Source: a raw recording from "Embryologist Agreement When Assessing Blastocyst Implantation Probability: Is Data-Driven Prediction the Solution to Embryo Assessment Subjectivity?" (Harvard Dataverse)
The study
Embryologists and a data-driven model graded these videos for implantation probability, and three embryologists also gave standard morphology scores. There are no treatment or control groups. The grade and outcome of this embryo are not given.

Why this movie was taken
It is one recording of the set collected for that grading, not chosen for a particular event. It shows one living human embryo in a round culture microwell of a time-lapse incubator (EmbryoScope-type, inferred); the large ring is the wall of the well. Grey is label-free transmitted light at a single focal plane, with no fluorescent marker. 470 frames, about 15 min apart (slightly uneven), run from 0.6 h to 117.9 h on the instrument's clock; frame 100 = 25.4 h, 200 = 50.4 h, 300 = 75.3 h, 400 = 100.3 h. Clock zero is not stated (inferred: insemination). No stimulus or treatment is recorded; insemination method, culture conditions and pixel size are unknown. Made from a compressed MP4, shrunk from 500 to 360 px, corner labels blanked, one fixed linear contrast, no registration. Structures out of focus may be missed, and abrupt whole-field changes of position, focus or brightness are probably from the instrument or dish handling.

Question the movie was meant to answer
What can be seen of this embryo's form and development over time, and when does it change, for an observer grading its implantation probability?

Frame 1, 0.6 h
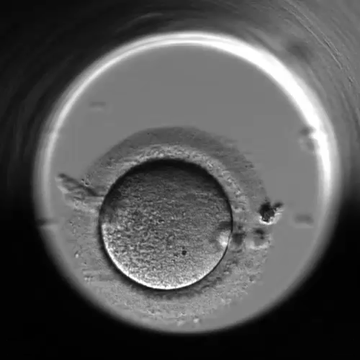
The system is a single human egg at the start of development, a cell that must run on stored maternal mRNA, protein and mitochondria until its own genome takes over, known from other work to occur mainly around the four- to eight-cell stage. Its granular cytoplasm is packed with organelles and still forms one smooth, undivided sphere. Around it lies the zona pellucida, the glycoprotein coat that binds sperm and later holds the blastomeres together; here it appears as a thick, rough-textured band, with scraps outside it that are probably remnants of cumulus cells.

Normally, sperm entry triggers calcium oscillations, completion of meiosis II with release of a second polar body, and formation of two pronuclei, followed by cleavage, compaction and blastocyst formation over about five days. The recording tests how far and how regularly this embryo follows that course.

At 0.6 h the cell shows no pronuclei and no furrow, which fits an egg just inseminated, although fertilization itself cannot be seen. The cell nearly fills the zona, leaving little perivitelline space. A small refractile spot at one edge may be a polar body or a local cortical feature, and the small dark cytoplasmic body is probably a lipid-rich or lysosomal inclusion.

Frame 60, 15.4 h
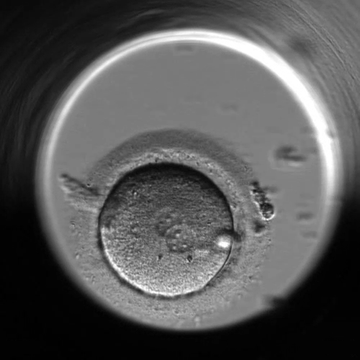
The egg has been activated and is now a zygote, building pronuclei, which almost certainly means fertilization succeeded. A faint nuclear outline emerges in the cytoplasm by about 8–10 h, becomes a sharp round pronucleus by 12.9 h, and by 15.4 h is larger and nearer the cell centre. A second, fainter outline now overlaps it, probably the other parental pronucleus lying partly out of focus, so two pronuclei are likely but not certain.

From other work, chromatin decondenses, acquires a nuclear envelope and swells by importing proteins, while sperm-aster microtubules and dynein draw the pronuclei together; DNA replication is probably under way. The small bodies inside are nucleolar precursor bodies, still scattered rather than aligned at the contact face.

Two dark inclusions now lie beside the pronuclei. A pale patch that appears at about 3.5 h travels around the cell at a nearly constant distance from its centre, past the cortex near the refractile spot, so the cytoplasm is turning or streaming as the pronuclei form rather than simply being drawn inward. The refractile edge spot has persisted since 0.6 h, so it cannot by itself show second polar body extrusion.

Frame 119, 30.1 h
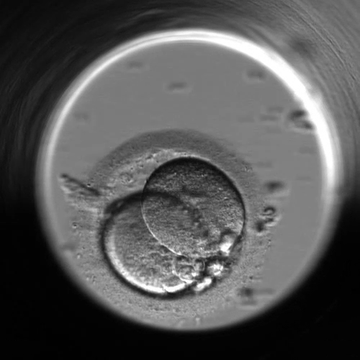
The zygote has completed its first mitosis and is now a two-cell embryo, but it shed cytoplasm in doing so. Two overlapping pronuclei are clear at 17.9 h, settling the earlier doubt, with nucleolar precursor bodies mostly toward their contact. They fade at 19.6 h and are gone by 19.9 h while the dark inclusions stay visible, so envelope breakdown is likelier than focus loss. From other work, CDK1 activation dissolves the envelopes and a spindle gathers both parental genomes.

About three hours later the cell divides. It is round at 22.6 h, indented on both sides at 22.9 h and two separate blastomeres by 23.1 h, so the actomyosin furrow cut through within about half an hour. The blastomeres look similar in size and overlap in projection. A nucleus-like outline in one from about 26 to 28 h suggests return to interphase.

Fragments appear at 23.4–23.6 h, just after the furrow closes, where the blastomeres meet near the former refractile spot. They are probably membrane-bound blebs from a cortex destabilised by cytokinesis. The cluster looks smaller by 30.1 h, but the blastomeres have spread against it and rounded fragments now overlap the lower one, so displacement out of focus is at least as likely as reabsorption.

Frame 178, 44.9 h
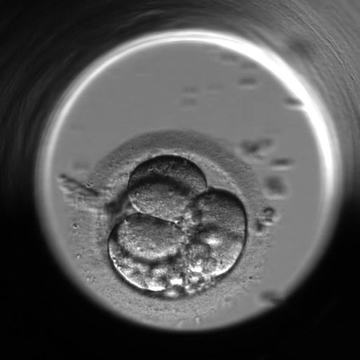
The embryo has gone through its second round of cleavage and is probably now at the four-cell stage, paused between divisions. The two blastomeres divide almost together. Both are intact at 34.9 h; the lower one is furrowing at 35.1 h, and its sister elongates at 35.4 h and is cut by 35.6 h. That lag of about half an hour follows a two-cell stage of roughly 12 h, so the cell cycles are closely matched. Even cleavage rounds of this kind predict blastocyst formation in other human embryos (PMC4294863).

The upper blastomere's cortex is briefly rough and blebbing at 35.6–35.9 h, then smooths by 36.1 h, a sign of cortical instability during cytokinesis.

Three blastomeres are clear. Curved edges crossing the upper and lower ones suggest a fourth lying at another depth, probably in a roughly tetrahedral packing. The arrangement barely changes from 37.6 to 44.9 h, fitting a long interphase of DNA replication; in other human embryos, major genome activation starts around now, though no nucleus is distinct here.

Fragments persist and have spread between and beneath the cells, displaced by division and probably joined by new ones near the upper cleft. This further weakens the idea that the blastomeres were reabsorbing them.

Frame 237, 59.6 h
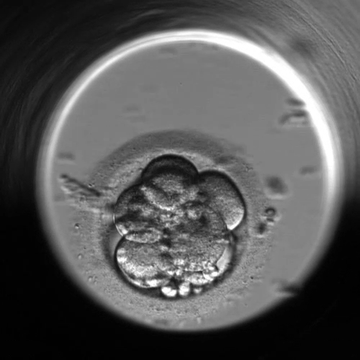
The embryo has entered its third round of cleavage, partitioning the same cytoplasm into smaller cells without visible growth. After a four-cell stage of about 13 h, cells begin dividing at 48.4–48.9 h: the large right-hand blastomere is replaced by smaller, overlapping cells, and the lower group rearranges within the same half hour, probably through division. The new cells then shift for another hour or so, some moving deep to the others.

The upper blastomere lags by about five hours. It rounds by about 50 h, elongates at 53.6 h and is cut into two smaller cells by 53.9 h. Mitotic rounding, in which actomyosin tension and osmotic pressure make room for a spindle, may explain the last part of this, but the cell stays round for more than three hours, so loss of contact with its divided neighbours probably contributes. The embryo kept close step in its second round but not in this one.

At least five blastomeres are distinguishable at 59.6 h. Overlapping edges suggest more, probably six to eight, but one focal plane cannot settle the count. From 57.1 h the cells mostly hold their arrangement, suggesting another interphase. Their rounded outer margins and deep clefts show that E-cadherin-dependent compaction, known from other work to come later, has not visibly begun. Fragments persist along the lower margin, so substantial reabsorption is still not evident.

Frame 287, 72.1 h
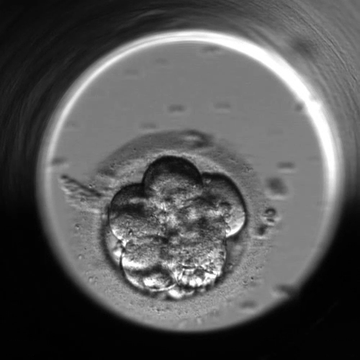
The embryo is holding a long interphase, with its cells settling against one another and no clear new cleavage. Five large outer blastomeres keep their identities throughout. Between 63.9 and 67.9 h, the lens-shaped overlap between the left and lower-left cells gives way to a single boundary, while the left cell bulges outward. Cortical tension and weak adhesion probably let the cells slide into better packing, without fusing or dividing. In other human embryos, this is when newly activated embryonic genes take over from maternal stores, which these images cannot show.

A small round body emerges at about 64.4 h at the cleft between the right and lower-right blastomeres. It then moves inward across the right cell, about a seventh of the embryo's width by 69 h, and stays there to 72.1 h. Starting in the cleft favours a fragment sliding over the cell, although a vacuole formed at the cell's edge remains possible. A dark band crosses the lower-left cell from about 70 h and persists at 72.1 h, perhaps an early furrow or only overlapping edges. Fragments now lie partly over the lower cells, suggesting displacement. Clefts remain deep, so compaction still has not visibly begun.

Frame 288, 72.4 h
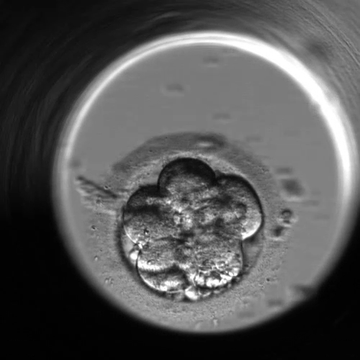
The embryo is still in the same stage, with no resolved cleavage or compaction in these 15 minutes. The well wall, zona, cumulus remnants and blastomeres all shift together, so this is a dish or stage movement rather than embryo motility. Within the zona, the five large outer cells keep their contacts and deep clefts.

The dark band across the lower-left blastomere neither deepens nor separates two cells. A similar band crosses the left blastomere, so overlapping cell edges now seem somewhat likelier than a furrow, although 15 minutes is too short to exclude slow cleavage. The round body in the right blastomere is still present and keeps its place in that cell, which fits a vacuole or an overlying fragment that is staying put. Small granules in the left and lower-left cells look sharper, but a slight focus change could explain that. Fragments remain along the lower margin, with no sign of reabsorption.

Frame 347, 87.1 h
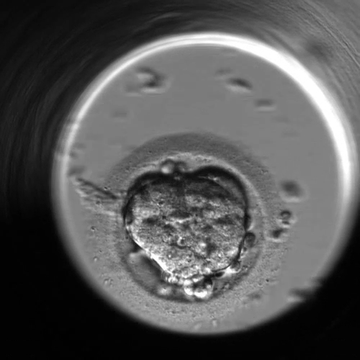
The embryo has divided again and then compacted into a morula. The five outer blastomeres still stand apart at 74.9 h. From about 75.6 to 77.9 h smaller, overlapping cells replace them on the right and lower sides, which fits a fourth cleavage round, though the cells cannot be counted.

Compaction follows directly. The cleft between the top and right cells has flattened by 77.6–78 h and those on the upper left by 79.6 h. It is not a smooth advance. A large lower-left cell rounds out at 80.9–81.6 h, then at 81.9 h its margin draws in within 15 minutes, leaving a narrower lobe and a wide space against the zona; division, contraction or slipping to another depth could each do this. The lower cells are incorporated by 84.6 h. An upper-right cell then bulges out at 84.6–85.6 h and is pulled flat by 87.1 h, leaving a shallow notch. From other work, cortical actomyosin contractility drives this, while E-cadherin holds the spreading contacts and outer cells begin to polarize, preparing the trophectoderm–inner cell mass split.

Fragments remain in the widened perivitelline space, and new small bodies line the upper and right edges, either shed or squeezed out. Exclusion of whole cells is possible but unresolved. No blastocoel is visible.

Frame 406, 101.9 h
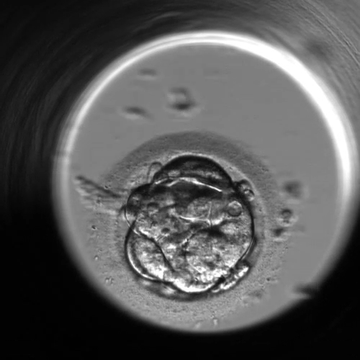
The embryo finishes compaction, loosens again, tightens, and by 101.9 h is probably beginning to form a blastocoel. The mass is most compact at 88–89.6 h, when the lagging upper-right cell has been drawn in. Lobes then bulge from its lower-left, lower and top margins from about 90.5 h, and the largest comes late: a rounded cell stands out on the upper left at 97.4–98.6 h before being flattened back by 99.6 h. Outer cells may be rounding for another division as contacts relax, although no furrow is resolved. In other human embryos, loosening and re-compaction occur in more than half of morulae, and only a minority of episodes accompany division (PMC9883889).

By 101.9 h sharp, curved boundaries run through the mass. A thin, bright arc underlines the top dome, which looks like a stretched outer cell, and a dark, less granular zone has opened just beneath it. Fluid is probably collecting there. In other embryos, Na⁺/K⁺-ATPase draws water in behind tight junctions, and small pockets later merge.

The embryo now nearly fills the zona, pressing fragments against it at the lower right. A round, vacuole-like body appears near the middle by about 89.5 h and shifts to the right side by 101.9 h.

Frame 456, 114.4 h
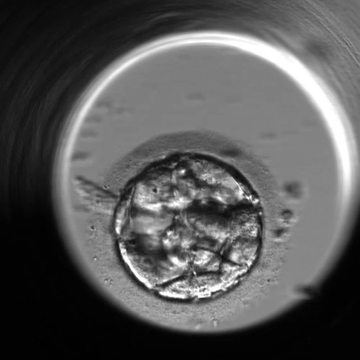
The embryo forms a probable blastocoel, loses it, and then re-expands into an early blastocyst. The clear space beneath the top dome enlarges from 102.4 h into a smooth, sharply bounded cavity at 103.9–104.6 h, as the embryo's outline grows by nearly a tenth. It then shrinks over about an hour: the cavity is small at 105.1 h and gone by 105.4 h, while the outer cells thicken and bulge apart with deep clefts. A slow leak through immature tight junctions or at dividing cells is likely; a single focal plane leaves this uncertain.

Recovery falters. Small clear gaps reopen beneath the lower-left cells at 106.9–107.9 h, but the outline contracts again by about 4% at 108.4 h and the gaps close. Expansion then runs steadily. Lobes flatten from 110 h, and by 112.4 h the outer cells form a smooth, continuous rim against the zona with clear spaces inside. The outline reaches its greatest area at 113.9 h, a fifth above that at 108.4 h, and has slipped by about 3% at 114.4 h. Ion-driven water entry behind a better-sealed trophectoderm would explain the growth.

Angular cell borders at the lower right fit a stretched epithelium. At 113.6–114.1 h a rounded, granular cluster stands out against clear fluid and is the best candidate for the inner cell mass, although overlying cells blur it by 114.4 h. Fragments remain squeezed against the zona, with no hatching.

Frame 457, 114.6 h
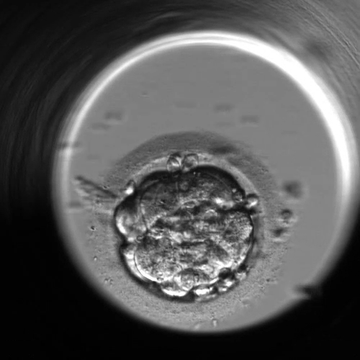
The early blastocyst has abruptly collapsed, within about 15 minutes. The embryo pulls away from the zona, most clearly along its top, while the zona and well wall stay in place, so this is not a dish movement. The smooth rim breaks into lobes, and the clear internal spaces are replaced by crowded, granular cytoplasm. The angular borders at the lower right disappear, as expected when a stretched epithelium loses tension.

This speed favours fluid escaping through a breach between trophectoderm cells over slow reversal of ion pumping. Cortical actomyosin probably helped squeeze the fluid out, and the loss strengthens the case that it had filled a blastocoel. In other human blastocysts such collapses are common and often followed by re-expansion; the trigger here is not visible.

Two round bodies at the top and others at the sides now stand free in the perivitelline space. They are probably fragments or excluded cells, previously flattened against the zona and now rounding up. The zona shows no opening.

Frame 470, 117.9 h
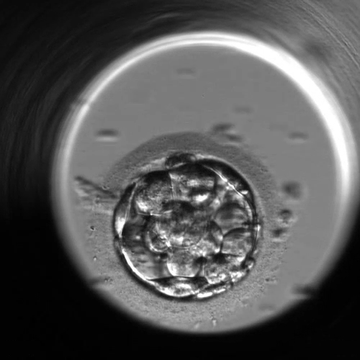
The blastocyst is refilling after its collapse, but has not yet recovered its former size. It emptied within about 15 minutes and begins to swell again within the next half hour, as expected if a brief leak resealed and ion pumps then slowly drew water back in. By 115.6 h outer cells on the left and upper right are stretched into thin, lens-shaped profiles, and clear space opens beneath the left wall. That space enlarges through 117.9 h, while the right side fills out later.

The outline grows little from 115.1 to 117.1 h, then faster, and by 117.9 h it has regained roughly half of the area lost in the collapse. The early restart shows that the trophectoderm kept, or soon regained, enough seal and pumping ability to hold fluid.

By 117.9 h a nearly smooth rim again lies against the zona, flattening the free bodies at the top and the fragments at the lower right. Fluid still appears divided among several spaces around a granular central group of rounded cells. These probably include inner cells, but overlying trophectoderm prevents a confident inner cell mass call. The zona is not obviously thinner and there is no hatching, so the recording ends with an early, partly re-expanded blastocyst.

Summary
The embryo begins by subdividing egg cytoplasm with little growth, then becomes an epithelium that encloses fluid. Two pronuclei are clear by 17.9 h and gone by 19.9 h. The first furrow cuts through at 22.9–23.1 h and fragments appear minutes later, probably as cortical blebs. The two blastomeres divide within about half an hour of each other, at 35.1–35.6 h, giving a probable four-cell stage. A third round starts at 48.4–48.9 h, but one blastomere waits until 53.9 h. After a long pause, smaller cells appear at 75.6–77.9 h. Compaction, known from other work to depend on actomyosin and E-cadherin, starts as that round ends and is strongest at 88–89.6 h, with fragments left outside.

The mass loosens from about 90.5 to 98.6 h and tightens again. A probable cavity grows from 101.9 to 104.6 h, empties by 105.4 h, and a smaller contraction follows at 108.4 h. An early blastocyst is present by 112.4 h, is largest at 113.9 h, collapses by 114.6 h and is only partly re-expanded at 117.9 h, probably as ion pumping draws water back behind a resealed trophectoderm. It has not hatched.

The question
The movie answers this partly. Form and timing are fairly clear: pronuclear loss (19.9 h), two cells (23.1 h), probable four cells (35.6 h), third cleavage round (48.4–53.9 h), deeply cleft blastomeres (72.4 h), compaction (77.6–89.6 h) and an early blastocyst (112.4–117.9 h). A grader would note in its favour the close timing of the second cleavages, and against it the persistent fragments, the five-hour spread of the third round, the loosening and the repeated loss of fluid. In pooled studies, spontaneous blastocyst collapse occurs in about 37% of blastocysts and is associated with lower euploidy and ongoing pregnancy rates (PMC10546075). Exact cell counts after four cells and inner cell mass quality remain uncertain, because cells overlap in a single focal plane; a rounded cluster at 113.6–114.1 h is the best candidate. The movie cannot give implantation probability: no outcome is supplied, and chromosomes and the endometrium are unseen.

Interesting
1. The embryo loses fluid at two speeds. The first cavity drains over about an hour (104.6–105.4 h), whereas the blastocyst's outline falls by 12% within 15 minutes (114.4–114.6 h) and regains roughly half of that in three hours. The changes are clear; a junctional leak followed by pumping is probable. Faster multi-plane imaging with a fluid tracer and membrane label could locate a leak, and ouabain on donated research embryos could test whether refilling needs Na⁺/K⁺-ATPase.

2. The compacted mass loosens at 90.5–98.6 h, ending with a rounded cell standing out at 97.4–98.6 h that is then drawn back in. Mitotic rounding or weak adhesion could explain this. Loosening and re-compaction is common in human morulae and only sometimes accompanies division (PMC9883889). The shape changes are clear but the cause is uncertain. Live chromatin and E-cadherin imaging would separate these options.

3. Fragments released just after first cleavage seem to persist outside the compacted mass, joined by new bodies during compaction. Some may be excluded cells, perhaps removing abnormal chromosomes. Persistence is fairly secure, though individual fragments were not tracked; the cell identity and purpose are speculative. DNA staining and sequencing of these bodies alongside the embryo would test this.

